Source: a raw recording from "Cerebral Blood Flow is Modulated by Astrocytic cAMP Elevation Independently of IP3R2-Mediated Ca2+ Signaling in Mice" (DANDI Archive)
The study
Astrocytes wrap the brain's blood vessels. The authors ask whether a rise in astrocyte cAMP changes vessel diameter, and whether this needs calcium release through IP3R2. AAV puts bPAC, a bacterial enzyme that makes cAMP under blue light, into mouse cortical astrocytes. The collection covers awake and anaesthetised mice, with control mice, IP3R2 knockouts, startle and whisker stimulation as comparisons.

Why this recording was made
It is one of several one-photon recordings of astrocyte cAMP around a blue-light pulse; it was not picked for what it shows and may be uneventful. Awake female C57BL/6j bPAC mouse, 11 weeks; somatosensory cortex from above. Left: Pink Flamindo fluorescence in astrocytes (brighter when cAMP rises); vessels are dark, single cells unresolved. Right: smoothed change from the first 18 s (mid-grey none, white brighter, black dimmer; range ±16.9%). Blue light is on from 18.9 to 19.9 s; the even flash then is light leak. The clip runs 0 to 119.2 s, 150 frames about 0.8 s apart, each averaging 4 raw frames, from part of a longer recording. Motion and bleaching are uncorrected; blood volume, movement and bleaching also alter brightness. Scale not recorded; the view may be rotated or mirrored.

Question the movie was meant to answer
Does brightness over the tissue or the vessels change after the blue-light pulse, and if so when, where, in which direction and for how long?

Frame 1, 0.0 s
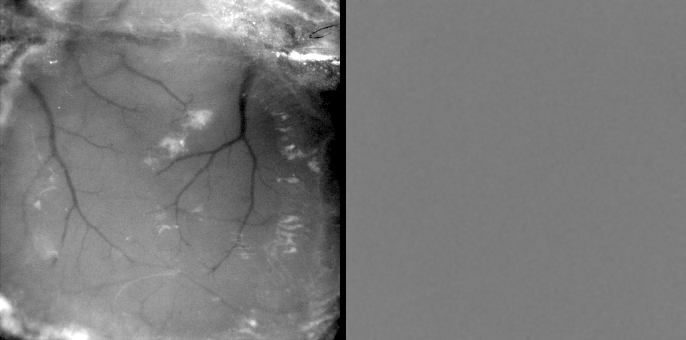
The cortical astrocytes are at rest, before any bPAC stimulus. Together they form the diffuse Pink Flamindo glow between the vessels, each point blending many cells and depths. Blood-filled surface vessels cross this glow as dark trees because haemoglobin absorbs light and the blood carries no sensor. Two thick trunks taper into finer branches over the tissue; their width and darkness suggest draining veins, though arteries cannot be excluded from one still frame. The bright patches and the ragged rim are probably window, bone or meningeal autofluorescence rather than astrocytes rich in cAMP.

Astrocytes normally make cAMP through their own adenylyl cyclases, for instance when noradrenaline arrives during arousal, and phosphodiesterases break it down. Their endfeet ensheathe penetrating arterioles and capillaries, so astrocyte signals could reach the smooth muscle and pericytes that set vessel calibre. Blue light will make bPAC produce cAMP directly, bypassing those receptors, to test whether that is enough to alter the vessels.

For now the change map is almost featureless, with no vessel outlines, so cAMP signal and blood volume sit close to their average for the first 18 s. Because the animal is awake, spontaneous arousal or movement could still shift both before the pulse.

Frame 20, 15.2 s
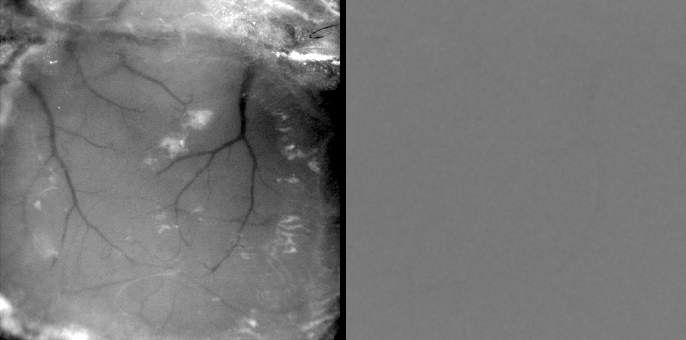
The astrocytes and vessels are still in their unstimulated state, and the cortex swings only slightly. Both trunks are briefly paler at 3.2 s, and between about 5 and 10 s the tissue is roughly 1% brighter than its 18-s average. By 11.2 s both trunks and their branches stand out faintly darker together and the tissue has dropped to roughly 1% below average. It recovers by 13.6 s and is about 1% dim again at 15.2 s, when only the thicker trunk with the wide branching keeps a very faint dark trace. No vessel shows an obvious change in width.

A little extra blood in the vessels, absorbing more light, would darken them and dim the tissue around them. Slow spontaneous swings in blood volume are common in awake cortex, so this is my preferred guess. The cortex does not shift sideways measurably, but a small change in focus could contribute, and a small fall in astrocyte cAMP cannot be excluded.

bPAC has not yet been driven, so these shifts show how much the signal wanders by itself. A response to the light should exceed this wander or last longer.

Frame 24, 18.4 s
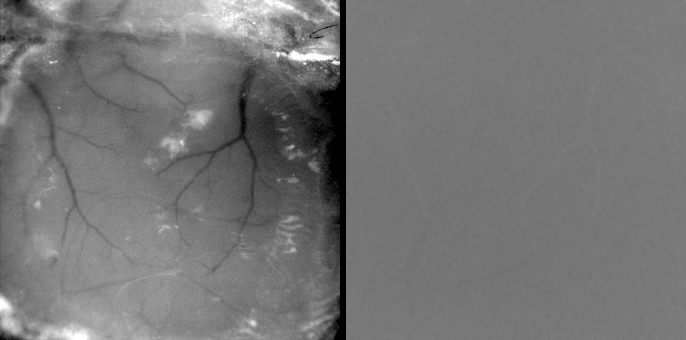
The astrocytes have not yet been driven by blue light, and the cortex still wanders within its resting range. The faint extra darkness over the widely branching trunk fades after 15.2 s. By 18.4 s that trunk and its branches, and more weakly the other large trunk, have a slightly lighter trace, while a thin vessel in the opposite part of the window looks slightly darker. Tissue between them is at most marginally dimmer than its average, and no vessel visibly changes width.

The lighter trunks could carry a little less absorbing blood, or blood with a different oxygen level, while the darker vessel holds a little more. That would suit a small spontaneous blood-flow swing, but this is a guess: slight brain movement or a change in focus could also make such faint traces. A tissue-wide cAMP rise is not evident. Vessel traces alone, at this strength, therefore cannot count as a bPAC response.

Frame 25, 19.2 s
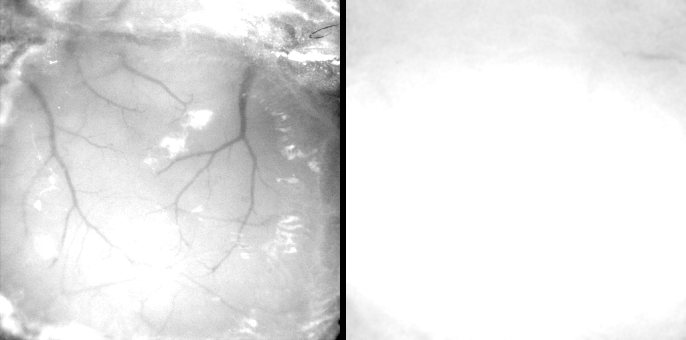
The blue light is now reaching the cortex, so bPAC in the astrocytes should be switching on, but this frame cannot show whether cAMP has risen. The whole view, including the bone and rim outside the astrocyte tissue, brightens within one frame, and the change map saturates over most of the window. That is light leak, perhaps with some blue-excited autofluorescence, and it would mask any Pink Flamindo signal.

The extra light is strongest over the tissue near the tips of the two vessel trees and weaker toward their thick trunks. If this reflects where the beam lands, astrocytes there probably receive the largest dose.

The vessels keep their layout, with no clear change in width; they look paler because leaked light lowers their contrast. In other work, bPAC stays active for many seconds after light ends, so astrocyte cAMP could keep building after the pulse. Only frames after the flash can test for that.

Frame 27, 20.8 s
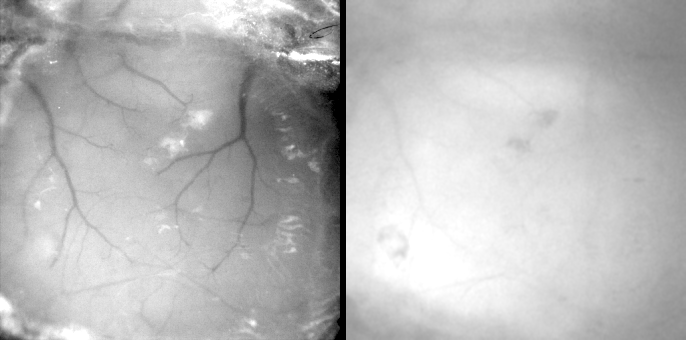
The blue light has ended, yet the astrocyte layer stays about 14% above its pre-pulse brightness over the central tissue, far beyond the earlier 1% wander. The change map is still saturated over much of the tissue at 20.0 s, and by 20.8 s this has shrunk to a small area beside one vessel tree's tips. This quick fall is largest where the leak was strongest, so it is probably mostly the tail of the leak. The rise weakens toward the bone and rim, and the bright patches gain proportionally less, which supports reading them as mostly non-sensor light.

What remains is probably newly made cAMP. Blue light can also briefly brighten some mApple-based sensors (PMC11095934), but Pink Flamindo without bPAC brightened little in cultured cells (PMC5544736). In a control mouse of this collection given the same pulse, brightness was back at its pre-pulse level by 20.8 s, although that window was lit differently and I do not know how strongly it expressed the sensor.

Both trunks and a few thin vessels show faint darker traces, clearest on the less branched trunk, meaning they brighten less than nearby tissue. Sensor-free blood explains this; a little extra blood is possible, but no vessel clearly widens.

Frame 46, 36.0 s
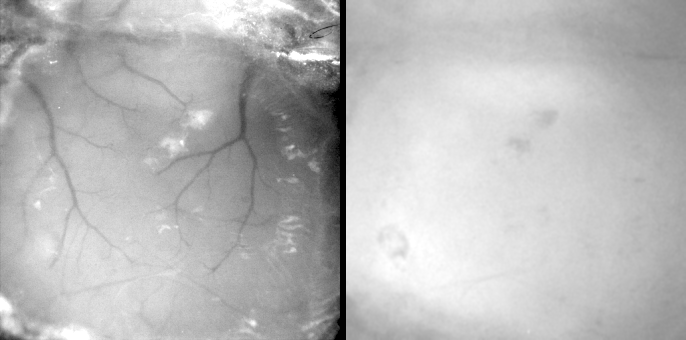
The astrocyte layer is still about 13% brighter over the central tissue and about 8% brighter beyond the widely branching trunk, 16 s after the light went off. Elevation this lasting, far above resting wander, favours a real cAMP rise driven by bPAC.

Vascular swings probably ride on this plateau. Both trunks and their branches stay darker through about 24 s, when the tissue is near 12%, and these traces nearly fade by 28.8 s as the tissue climbs to its highest level, about 15%. Both trunks darken again at 30.4 s, the tissue dips to about 11% at 32.0 s, and it then recovers. Blood volume may have risen, fallen and risen again, masking and unmasking fluorescence. The bone edge brightens along with the 28.8 s peak, so part of that peak is not specific to astrocytes and is not proof of cAMP build-up; a focus change could contribute, although the cortex does not shift sideways measurably. No vessel clearly changes width.

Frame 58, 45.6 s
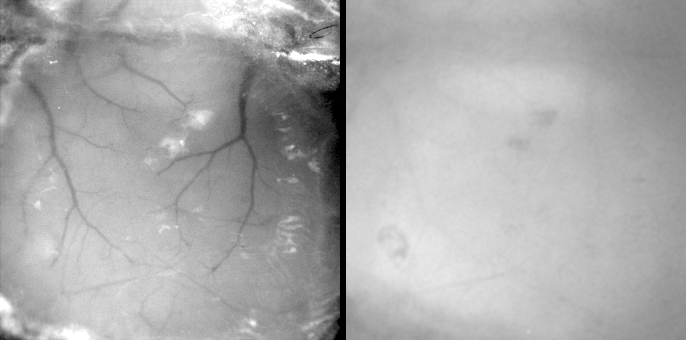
The astrocyte layer stays well above its pre-pulse level but is starting to lose its excess, mostly after 42.4 s. Tissue brightness dips through 38.4 s, recovers almost fully by 40.0 s, dips briefly at 41.6 s and then falls from 42.4 s to 45.6 s. The excess drops from about 13% to about 10% over the central tissue and stays lower beyond the widely branching trunk.

Phosphodiesterases lowering cAMP as bPAC shuts off in the dark could explain this, but bleaching or more absorbing blood could contribute. The fall is broad and reaches the bone edge weakly, so it does not separate these. The less branched trunk shows a hairline darker trace at 37.6, 40.8 and from 44.0 s, when tissue tends to be dimmer, which suggests small blood-volume swings on top of the plateau. No vessel clearly changes width, so a lasting calibre response to the cAMP signal is not evident here.

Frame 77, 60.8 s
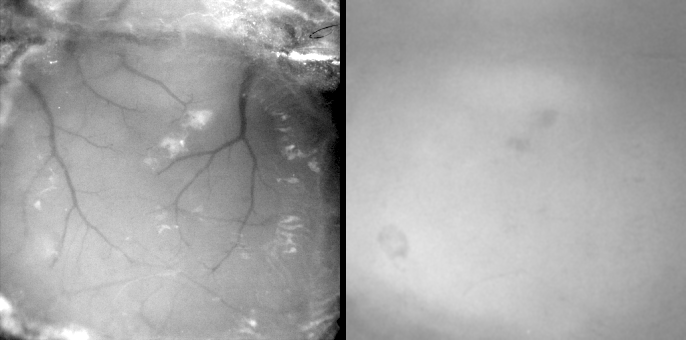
The astrocyte layer is slowly losing its post-pulse excess while faster, probably vascular, swings of about 3 percentage points ride on top. The tissue brightens until 51.2 s, dims by 52.8 s, rises again by 56.8 s, dims at 58.4 s and recovers by 60.8 s. It ends roughly 1 point below 45.6 s, still 9 to 10% above baseline over the central tissue; the loss is larger near the bone, where least remains.

Both trunks look darker at 52.8 s, lighter at 56.0 s, and the less branched one darker again at 58.4 s; by 60.8 s the traces have faded. Darker vessels coincide with dimmer tissue, which fits blood volume rising and falling within seconds, though small focus changes could contribute. Similar traces appeared before the pulse, so they do not establish a bPAC effect, and no vessel clearly changes width.

The slow decline suits phosphodiesterases gradually clearing cAMP, but some bleaching would look similar.

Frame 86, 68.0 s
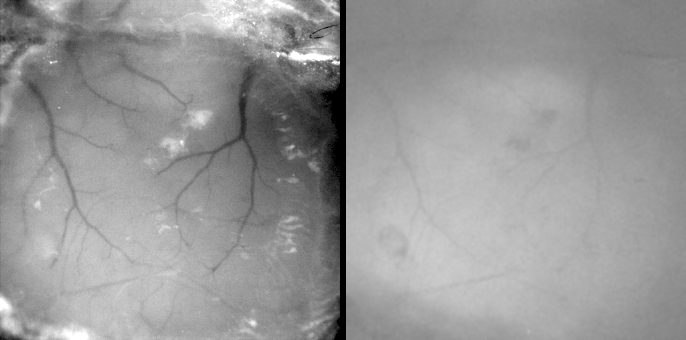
The cortical vessels probably take up more absorbing blood at the end of this interval, on top of the slowly fading astrocyte signal. The tissue dims slightly at 62.4 to 64.0 s, with hairline dark traces over the less branched trunk and a thin vessel near the trees' tips. It recovers by 66.4 to 67.2 s, then loses roughly 2.5 percentage points within about a second. At 68.0 s both trees and that thin vessel stand out darker together.

Phosphodiesterases would not be expected to lower cAMP across the whole field in one such step, and slow sensor recovery would not outline vessels. A spontaneous or arousal-related rise in blood volume fits better, though a small shift in focus could also darken the vessels. No trunk clearly widens, and dark traces like these also appeared before the pulse, so this is not clear evidence of a bPAC vascular response.

The astrocyte layer still sits about 7% above baseline over the central tissue, but the extra blood probably makes its remaining excess look smaller than it is.

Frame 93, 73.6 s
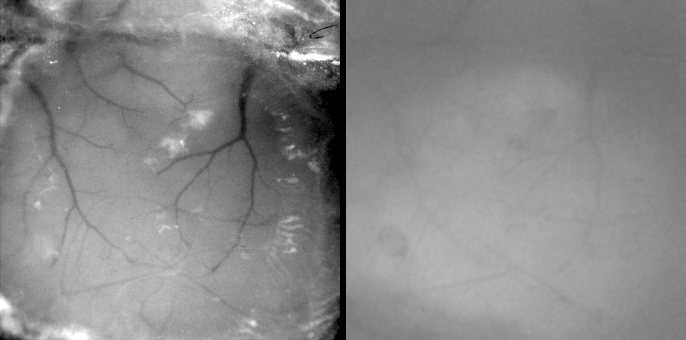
The vessels go through another fast swing, probably in blood volume, while the astrocyte layer keeps losing its post-pulse excess. The dark traces of 68.0 s fade and are essentially gone by 69.6 to 70.4 s as the tissue brightens again, so the step noted at 68.0 s was reversible and was not a loss of cAMP. Faint traces return by 72.0 s, then both trees darken together at 72.8 s as the tissue dims abruptly.

The tissue is dimmest just after the traces peak, at 68.8 and 73.6 s, while the less branched trunk is already fading. Surface-vessel and deeper capillary blood may therefore change at slightly different times, but brain movement could also explain the mismatch. The bone edge dips below baseline at 73.6 s too, so movement, bleaching or a light change probably contributes.

By my estimate about 4% excess remains over the central tissue, partly masked by this dip. No trunk clearly widens.

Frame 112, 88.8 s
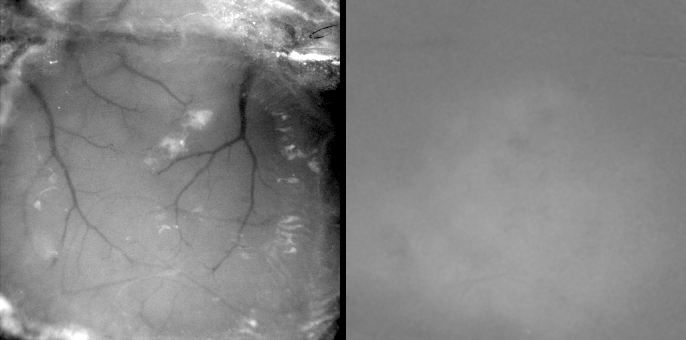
The astrocyte layer loses much of its remaining excess, while the vessels swing from less to probably more absorbing blood. After 73.6 s the tissue regains only about 1 percentage point, then stays near 5 to 6% through 80.0 s although the dark vessel traces fade. Much of the recent fall therefore outlasts the vascular swing that accompanied it. At 81.6 to 82.4 s the tissue brightens to about 7.5% and both trunks show paler traces; by 84.0 s both trees are darker, and by 85.6 s those traces have largely faded. Brief emptying then refilling of surface vessels fits, but a focus change could contribute, and pale traces also preceded the pulse. No trunk clearly widens.

The tissue stays low after the traces fade and ends about 3 to 4% above baseline over the centre and tips, near baseline beyond the less branched trunk. This lasting loss, unlike the brief dips, suits phosphodiesterases clearing cAMP; bleaching or slower changes in deep blood could add to it. The bright patches also stand out less, but they do so during blood swings too, so their contrast does not isolate Pink Flamindo. The bone edge sits slightly below baseline, so some general dimming contributes.

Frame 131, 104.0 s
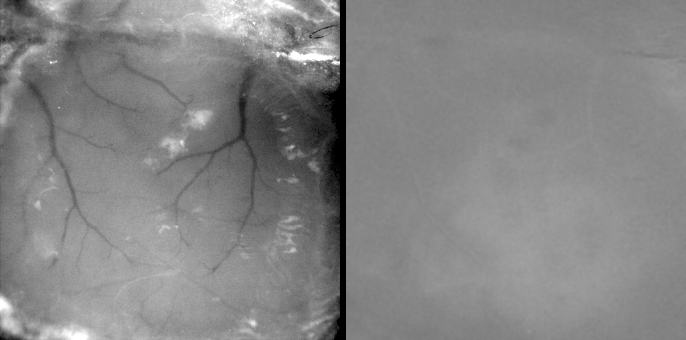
The astrocyte layer's post-pulse excess keeps shrinking, but slowly. By my estimate about 2 to 3% remains over the tissue around the vessel trees' tips, where the light leak was strongest, while the side beyond the less branched trunk and the tissue near the bone are close to baseline. The bright patches are still slightly darker than this tissue in the change map, so some Pink Flamindo signal probably remains above rest. Phosphodiesterases finishing clearance of bPAC-made cAMP would fit, most slowly where the dose was highest, but a light-dose-dependent sensor artefact would fade in the same place.

Vessel traces still come and go within seconds. Both trunks are paler at 91.2 s; at 93.6 s the tissue dims and the thin vessel by the tips darkens; by 104.0 s both trunks are faintly pale again. Less absorbing blood could explain the pale traces, but at 104.0 s the bone edge also changes and that thin vessel looks less distinct beside a brighter strand, so brain movement or a focus shift probably contributes. No trunk clearly changes width.

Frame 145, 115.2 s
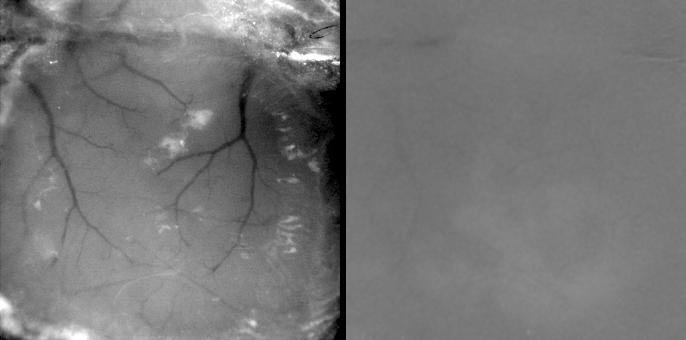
The cortical vessels probably swing from holding slightly less absorbing blood to slightly more, and this temporarily hides what remains of the astrocyte signal. Pale traces over both trunks are clear at 108.0 s and have weakened by 113.6 s. By 115.2 s the tissue has lost another 2 to 3 percentage points, and the less branched trunk is faintly darker instead, with the thin vessels near the tips more distinct. The bone edge brightens and darkens on a similar schedule, so focus, lamp drift or scattered light probably contributes. No trunk clearly changes width.

The astrocyte layer now lies near baseline around the tips and 1 to 2% below it elsewhere, so the tips still stand slightly above their surroundings. Phosphodiesterases would not clear cAMP across the whole field this abruptly, so this is not a clean end to the response. The patches' imprint weakens in the same fast step without vanishing, which fits blood absorbing tissue light beneath patches that lie above the cortex.

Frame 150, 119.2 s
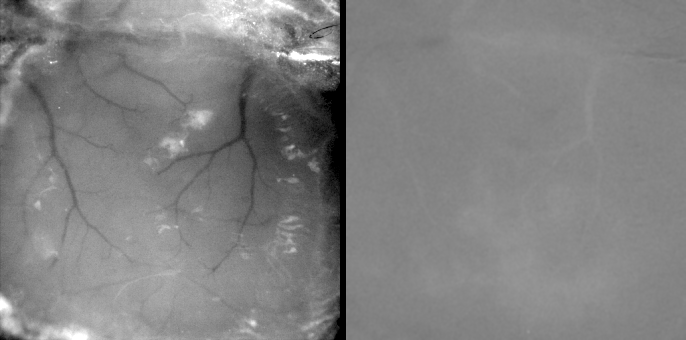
The cortical vessels swing back, probably from slightly more absorbing blood to slightly less, so the dimming at 115.2 s was again reversible. The widely branching trunk is faintly pale at 116.0 s and loses this trace while the tissue is dim at 116.8 to 117.6 s. By 119.2 s both trunks and a short vessel near the bone are pale together as the tissue brightens. The bone edge brightens too, so a focus or lamp change probably contributes. No trunk visibly changes width.

The astrocyte layer ends about 2% above baseline around the tips and 1% or less elsewhere, within or close to the vascular swings. The lasting effect of the pulse is therefore a broad brightening of 12 to 15% over the central tissue at its highest, which halves about 50 s after the light and is nearly gone within 80 to 100 s. Phosphodiesterases clearing bPAC-made cAMP is the likeliest reading. A control mouse of this collection given the same pulse shows no such lasting brightening, which argues against slow Pink Flamindo recovery, though one animal with a differently lit window does not settle it. The vessel traces, which also occurred before the light, do not establish a vascular response.

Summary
Cortical astrocytes make and clear cAMP while their endfeet contact vessels that set blood supply. Blue light bypasses astrocyte receptors by driving bPAC directly. Before the pulse, tissue brightness wandered by about 1%, and faint vessel traces came and went (3.2, 11.2 and 18.4 s), probably from spontaneous blood-volume swings. Light leak masked the sensor at 19.2 s and probably still added to it at 20.0 s. Afterwards the astrocyte layer stayed bright: about 14% up over the central tissue at 20.8 s, 12% at 23.2 s, highest near 15% at 28.8 s and 13% at 36.0 s. The excess then shrank to 9 to 10% at 60.8 s, about 5% at 73.6 s without much rebound, 3% at 88.8 s and 2% or less at 119.2 s. bPAC activity outlasting the light, followed by phosphodiesterase clearance, probably explains this. Swings lasting seconds rode on the decline, with vessels darker at 68.0 and 72.8 s and paler at 81.6, 108.0 and 119.2 s.

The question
This movie answers partly. Tissue brightness clearly rises after the pulse: it outlasts the leak at 20.8 s, remains near 13% at 36.0 s, halves about 50 s after the light and is nearly gone within 80 to 100 s. The rise covers most of the window, is weakest near the bone and persists longest around the vessel tips. It is probably astrocyte cAMP. A control mouse given the same pulse was back at baseline by 20.8 s, and under anaesthesia this same mouse, given a shorter pulse, brightened gradually to a peak about 6 to 7 s after the light, as cAMP build-up predicts. One control with a differently lit window and unknown sensor level is not a full test.

Vessels darken or pale briefly in both directions, including before the pulse. No lasting change in trunk width is detectable, so no light-driven vascular response is established. Small, brief or deep calibre changes could be missed.

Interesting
1. The trunks were dark from 20.8 to 24 s, nearly lost this trace at 28.8 s as the tissue peaked, then darkened again at 30.4 s. Arousal by the flash or astrocyte cAMP could have moved blood volume. Confidence is low, because similar swings occurred without light and two other awake bPAC recordings lack the 28.8 s rebound. Repeated pulses with reflectance imaging and pupil tracking would test this.

2. The last excess lay around the vessel tips, close to where the leak was strongest. A larger light dose may make more cAMP, which takes longer to clear. Confidence is moderate for the overlap and low for the cause. Moving the beam, grading its power and blocking phosphodiesterases would help.

3. After the pulse, the trunks' traces tended to lead tissue brightness by about one frame (0.8 s), as at 68.8 and 73.6 s. Surface and capillary blood may change at different times. Confidence is moderate for the lag, which two other awake bPAC recordings share and the control does not, and low for the cause. The cortex does not shift sideways measurably, but focus could still contribute. Faster imaging at a haemoglobin-isosbestic wavelength, with two-photon diameter measurements, could separate these.

